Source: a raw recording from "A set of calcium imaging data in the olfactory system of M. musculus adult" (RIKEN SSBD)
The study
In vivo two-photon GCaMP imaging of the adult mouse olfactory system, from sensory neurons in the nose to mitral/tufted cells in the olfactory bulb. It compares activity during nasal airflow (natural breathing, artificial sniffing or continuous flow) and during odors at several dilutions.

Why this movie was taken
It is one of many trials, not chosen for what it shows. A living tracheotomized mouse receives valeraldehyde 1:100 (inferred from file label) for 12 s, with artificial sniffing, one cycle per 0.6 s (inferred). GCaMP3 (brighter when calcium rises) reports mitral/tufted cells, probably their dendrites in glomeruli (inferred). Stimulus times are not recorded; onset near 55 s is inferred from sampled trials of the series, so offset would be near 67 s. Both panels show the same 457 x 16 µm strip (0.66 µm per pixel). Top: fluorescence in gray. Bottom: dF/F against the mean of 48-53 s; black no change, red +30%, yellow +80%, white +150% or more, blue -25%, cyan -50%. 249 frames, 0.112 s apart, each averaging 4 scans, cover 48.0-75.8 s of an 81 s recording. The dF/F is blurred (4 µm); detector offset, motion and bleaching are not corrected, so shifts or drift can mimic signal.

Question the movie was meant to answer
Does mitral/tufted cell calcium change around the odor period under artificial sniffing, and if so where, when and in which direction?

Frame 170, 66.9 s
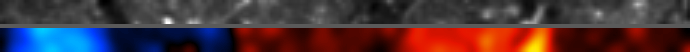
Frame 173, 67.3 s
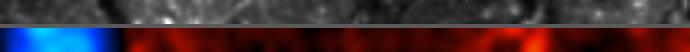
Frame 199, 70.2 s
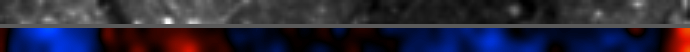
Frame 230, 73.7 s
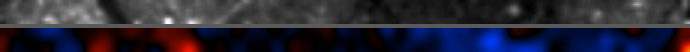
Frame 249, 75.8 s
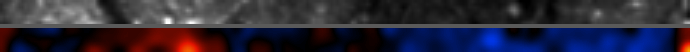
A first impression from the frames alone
Off-response in tissue that odor did not excite, starting on the first clean-air sniff and lasting to the end. Seen: this neuropil sits a few percent below baseline with a halved ripple during odor, jumps to about +10-13% near 67.2-67.3 s, and keeps a raised mean and strong ripple until 75.8 s. By 67.8 s the increase stops sharply at the border with the odor-excited half. Inference: release from weak interneuron inhibition, rebound in mitral/tufted cells, or stronger airflow drive after an odor-induced change. Persistence for over 8 s is long for a simple rebound. Bright puncta near the bottom edge inflate the late mean, so the sharp onset is stronger evidence than the plateau.

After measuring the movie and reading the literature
One glomerulus brightens when the odor stops
In four of four trials from one field of view and one odor, a patch of smell-processing tissue about the width of one glomerulus, which the odor barely changed, brightened at the inferred odor end to about 10-14% above its starting level on average and stayed raised to the end of the movie; the cause was not tested.

What cannot be said comes first: no blank valve switch, stopped-flow trial or sensory-axon recording was available, so the cause of this response is untested. The four trials are of one field, one odor and one glomerulus-sized patch.

The strip shows mouse olfactory bulb under steady artificial sniffing during one long odor exposure. Glomeruli on the right brighten strongly; the one on the far left brightens, then sinks well below baseline. Between them lies a patch about 63 µm wide that the odor hardly changes. When the odor ends, this patch brightens.

That is confirmed in 4 of 4 trials. In the main movie it goes from -5.6% late in the odor to +13.7% just after and +11.1% at 72-75.8 s. Steps at 67.15 s are +8.9 to +19.1%; the largest sham step in any trial is 7.4%, so trial 11 is marginal by that test. Across trials the patch averages +13.7 +/- 0.5% early and +10.3 +/- 1.3% late. The rise is diffuse: 98-100% of its pixels brighten and their pattern is kept.

Several results limit the claim. The main movie had drifted up 7% before the odor, so its gain over that level is only 5-7%. The post-odor sniff ripple clearly exceeds baseline in 3 of 4 trials, not the main one. The dip during odor is small, absent in trial 11, and trials 11 and 12 rise briefly at odor onset.

Could processing have produced it? Each frame averages four scans and is lightly smoothed, which blurs timing by about a frame but cannot make a sustained local step. The dF/F coloring was not used; display levels were. Detector offset is not subtracted, so percentages are approximate. Motion predicts at most about 1.2%, and light from neighbors predicts a fall, not a rise. A small focus shift is not fully excluded.

The rise begins two to three frames after the excited neighbors leave their odor range, and these then stay below baseline. I infer that restraint from them is lifted and kept off (about 45%). A weak suppression of the patch's own sensory neurons with rebound, or a flow change at offset, are live rivals.

Offset responses and rebound are known in juxtaglomerular neurons (PMC3578271), and off-responses occur in mitral cells (PMC4219419). What remains new is the patch-wide extent and duration over 8 s in output-cell neuropil. The source paper could not be read and may plot it. I score it a replicated new case of a known kind.

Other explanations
(1) Sensory-neuron origin, ~25%: the odor weakly suppresses or antagonizes this glomerulus's sensory neurons, which rebound on clean air. For: onset on about the first clean sniff, one-glomerulus border. Against: nothing decisive; untested. (2) True response to valve switching, residual odor or a flow change at offset, ~20%. For: no blank trials; trials 11 and 12 also rise at odor onset (+8.0, +4.8%). Against: trials 13 and 15 fall at onset (-3.5, -6.9%), and a brief transient would not last over 8 s; a lasting flow change stays possible. (3) Release from the far-left glomerulus, <5%: it sinks below baseline from about 59 s, does not change at 67 s and recovers over 69-76 s. (4) Light leaking from neighbors, <3%: coupling measured during odor predicts -6.6 to -11.7% after offset; seen +12.1 to +14.7%. (5) Motion, puncta or detector step, <5%: motion-only prediction within about 1.2% in 4/4 trials, diffuse rise, pattern kept (odor-post r 0.93-0.94). A small z shift is not excluded but should not recur at one sniff inside one border. (6) Hemodynamics may add to the slow plateau and neighbor undershoot, not to an onset within a few 0.11 s frames.

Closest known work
Nearest: PMC3578271 (passages opened): mouse juxtaglomerular neurons with transient OFF calcium responses locked to odor offset at three stimulus durations, and odor-inhibited cells with rebound spiking above baseline in 4 of 7. Same: offset-locked rise, rebound. Left as new: M/T neuropil across a glomerulus-sized patch, lasting over 8 s, riding on clean-air sniffs. PMC4219419 (passages opened): mitral cells occasionally show off-responses (citing Davison and Katz 2007, Kato et al. 2012). Same: output neurons. Differs: single cells; no sustained sniff-locked description in the passage. PMC8127944 (passages opened): M/T glomeruli under plumes; includes 1 s after the plume because inhibition can induce rebound in tufted cells (citing Cavarretta 2018). Differs: assumed, short. PMC8059884 (passages opened): M/T suppression nearly always accompanies reduced glutamate input, supporting rival 1; no offset-triggered rise in the passages. PMC3610170 (passages opened): apparent offset responses explained by sniff bursts in awake mice; here sniffing is artificial and steady at 1.67 Hz. PMC7335155 (passages opened): antagonism in sensory neurons; no rebound in passages. PMC4672005 only cites odor afterimages (Patterson 2013), not read. PMC4585128 and PMC8275716: no relevant passage found.

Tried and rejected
Edge puncta (masked; step and plateau remain). In-plane motion (static-image simulation, within about 1.2%). Global detector step (gap and left glomerulus do not step up). Saturation in used rows (none). Light leak from neighbors (predicts a fall). Chance (sham steps; trial 11's margin is narrow). Release from the far-left glomerulus (timing wrong). Graded link of undershoot to plateau (none visible, n=4). Sniff-phase change (shared with other regions, may be frequency error; not claimed). Not testable: blank valve switch, flow stop, sensory-axon imaging, other odors, recovery after 75.8 s, z shift.

